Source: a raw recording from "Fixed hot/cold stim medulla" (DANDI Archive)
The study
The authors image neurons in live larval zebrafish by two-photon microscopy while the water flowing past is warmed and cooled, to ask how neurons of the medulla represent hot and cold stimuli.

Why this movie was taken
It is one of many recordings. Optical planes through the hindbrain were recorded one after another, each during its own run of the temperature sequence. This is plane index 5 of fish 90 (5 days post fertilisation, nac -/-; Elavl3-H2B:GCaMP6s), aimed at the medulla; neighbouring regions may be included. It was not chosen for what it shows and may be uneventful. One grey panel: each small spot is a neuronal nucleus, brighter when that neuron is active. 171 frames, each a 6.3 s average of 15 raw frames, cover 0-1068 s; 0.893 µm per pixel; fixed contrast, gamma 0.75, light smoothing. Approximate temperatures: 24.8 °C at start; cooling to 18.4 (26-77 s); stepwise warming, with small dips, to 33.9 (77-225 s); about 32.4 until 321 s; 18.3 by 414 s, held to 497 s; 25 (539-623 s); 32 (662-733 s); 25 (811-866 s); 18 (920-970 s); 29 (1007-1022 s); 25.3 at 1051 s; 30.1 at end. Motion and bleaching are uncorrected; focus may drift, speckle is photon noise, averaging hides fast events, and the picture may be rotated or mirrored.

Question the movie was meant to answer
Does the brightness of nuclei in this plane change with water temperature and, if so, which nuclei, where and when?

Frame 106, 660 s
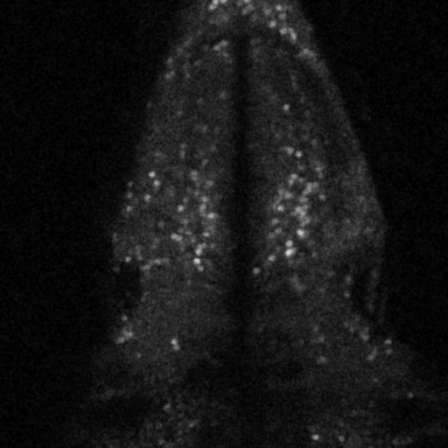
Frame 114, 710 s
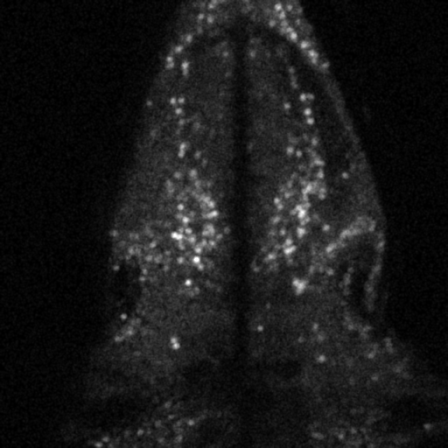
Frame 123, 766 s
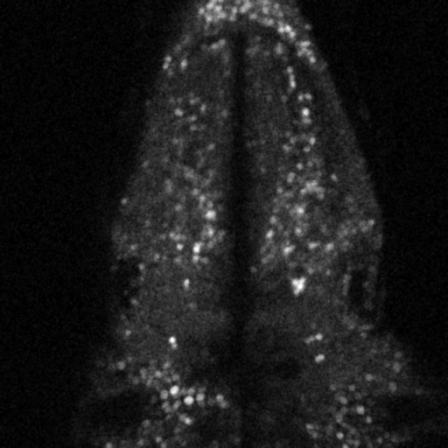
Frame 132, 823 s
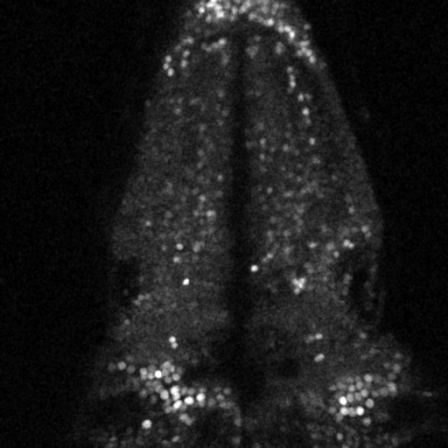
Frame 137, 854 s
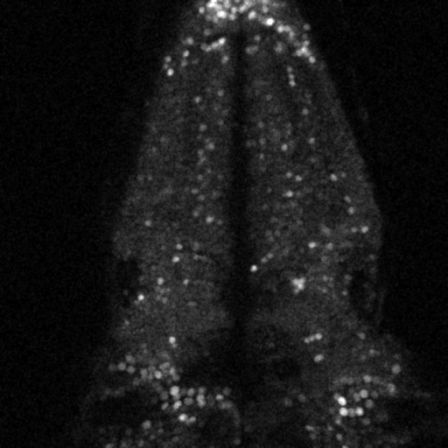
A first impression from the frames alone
The hindbrain shows two activity states at 25 °C, depending on whether it was last cold or warm. After cold (547-620 s, 25 °C) the columns form a sparse, bead-like chain, the tight medial cluster and close pair are absent, and the broad-end neurons are almost dark. After warmth (823-854 s, also 25 °C) the chain is not conspicuous, the tight cluster, lone nucleus, close pair and their opposite-side partners are lit, and the broad end is bright. The starting 25 °C state (25 s) resembles the after-cold one. Several populations therefore differ at one water temperature, which would suit a circuit carrying a trace of recent warmth. The serious alternative is that tissue or mount expansion relaxes slowly, so that a different depth is imaged after warmth.

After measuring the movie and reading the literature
Some fish hindbrain neurons outlast recent warmth
At the same 25 °C, more hindbrain neurons of one larval zebrafish were lit after warm water than after cold water, and a minority, including four small spots followed closely, behaved like a slow running average of recent warmth; there was no sign of two stable brain states, and a small change of imaging depth was not fully excluded.

Untested first: no z-stack, red marker, behaviour or usable second fish is available, so depth and generality remain open.

Does the medulla look different at one temperature depending on what came before? In this plane, yes: 85 of 212 bright spots are brighter late after warmth than after cold, 4 are dimmer, and 123 show no change. The two after-cold holds differ evenly (16 up, 12 down), and their spot patterns agree (r 0.91) far better than after warmth (0.56). The tight cluster, lone nucleus and pairs are several-fold brighter (4 of 4). The bead-like chain does not switch off: 24 of 24 chain-area spots keep more than half their contrast and are merely lost among others.

The projection could mislead here. Each frame is one optical plane averaged over 6.3 s, with no motion correction, and heat slides the tissue by about 5 px with slow recovery. A shift in depth could light or hide nuclei. Dim texture still matches between holds (0.65-0.72, against 0.73-0.80 for other 25 °C periods and 0.04-0.06 for a plainly different plane), and displacement cannot predict the named spots. But the match is slightly worse after warmth, and displacement predicts one plane 8 group as well as memory (0.79). Averaging over 6.3 s cannot create minute-long persistence; slow nuclear calcium could in particular cells.

Two behaviours are mixed. Broad-end cells light around cooling from heat and fade within the hold (45 spots); no model transferred for them. The named spots rise in warmth and outlast it. A slow average of warmth fitted on the first half predicts the second half best in 4 of 4 (R² 0.57-0.80). Among warm cells chosen on the first half only, it predicts and beats instantaneous, rate and displacement models in 25 of 71 (plane 5) and 57 of 120 (plane 8), so most cells in each plane do not pass. A hysteretic switch does better than memory in 10 of 71 and 15 of 120, and the tight cluster's quick drop near 20-22 °C suits a cold-triggered shut-off too.

Seen: a history-dependent pattern at 25 °C in two planes of one fish. Inferred: slow integration of warmth in a minority. Unknown: mechanism and function. Two stable states are not supported: the signals fade and vary from cell to cell.

Nearest opened paper: PMC10310322, which cites temperature-integrating neurons as already known. What may be new is the matched-temperature comparison in these cells. The source paper was not found.

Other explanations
1. SLOW MOUNT/TISSUE RELAXATION CHANGES DEPTH (about 20-25% as main cause; probable minor contributor). For: movement lags temperature and differs by about 5 px between holds; displacement alone predicts the post-selected sustained group of plane 8 well (test R² 0.79) and beats memory in 8 of 71 and 20 of 120 cells; texture score is slightly lower after warmth, 0.65 round the tight cluster vs 0.71-0.76 elsewhere, and worst in the broad-end patch (0.43). Against: displacement fails for 4 of 4 named spots (test R² -0.38 to -0.86); sustained cells are bright at dy -2.4 (395-410 s, 0.63) but dark at dy -3.2 (1005-1045 s, 0.10); texture still matches.
2. COOLING-RATE RESPONSE (likely for broad-end cells). They rise near cooling from heat, barely at the first cooling from 25 °C, and decay in the hold. But no model, rate or memory, transfers for them in plane 5 (test R² -0.01 or below), so this label is inferred from timing. Rate models reach only 0.09-0.37 for the named spots.
3. SLOW INDICATOR OR LAGGING TISSUE TEMPERATURE (about 10% as sole cause). Against: warm cells in the same frames fit taus of 5-20 s (11 of 42 well-fitted in plane 5, 42 of 100 in plane 8). Cell-specific slow clearance stays open.
4. HYSTERETIC ON/OFF SWITCH. In its favour: it beats memory in 10 of 71 and 15 of 120 cells, nearly ties for the left pair (0.66 vs 0.73), matches the plane 8 post-selected group (0.76 vs 0.79), and suits the tight cluster's quick drop. Against: poorer in 4 of 4 named spots and negative on mean warm-cell traces (-0.21, -0.28).
5. SPONTANEOUS OR MOTOR STATE: untested, no behaviour record; recurrence in two epochs and a second run makes it unlikely as sole cause.

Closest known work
PMC10310322 (MINE, eLife 2023; passages opened) is nearest. Same: larval zebrafish, nuclear GCaMP6s, two-photon, temperature stimuli, hindbrain included. It states that earlier work found rate-of-change neurons (Haesemeyer 2018) and neurons 'consistent with integration of temperature fluctuations' (Haesemeyer 2019, not opened), and warns that slow receptive fields may exceed its 10 s window or reflect the slow nuclear indicator. Left as new: comparing one temperature reached from cold and from warm, with persistence of about a minute in particular medullary cells; slow clusters there were enriched in forebrain.
PMC8456632 (BMC Biol 2021; opened): larvae at 18-33 °C, behaviour only; after 20 min at a new temperature, no significant effect of whether the previous one was lower or higher. Compatible with a trace of a minute or two.
PMC10611468 (thermosensory thalamus review; abstract only): background.

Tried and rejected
Whole-image phase correlation (contaminated by activity; replaced by block and non-rigid registration). Exponential fit of the tight cluster's decay (meaningless parameters). Cross-epoch prediction of broad-end cells in plane 5: every model fails, so no memory claim there. My earlier 'sustained' group fits (0.85, 0.79) used cells chosen partly on the test half; replaced by first-half selection. The texture windows last about 44 s, too coarse to show that depth was unchanged during the cluster's 12 s drop, so that argument is dropped. Fish 88 (plane moved), planes 13 and 17 (focus or field loss), and fish 73 (2 warm cells) gave no usable replicate. Temperature was interpolated from captions.

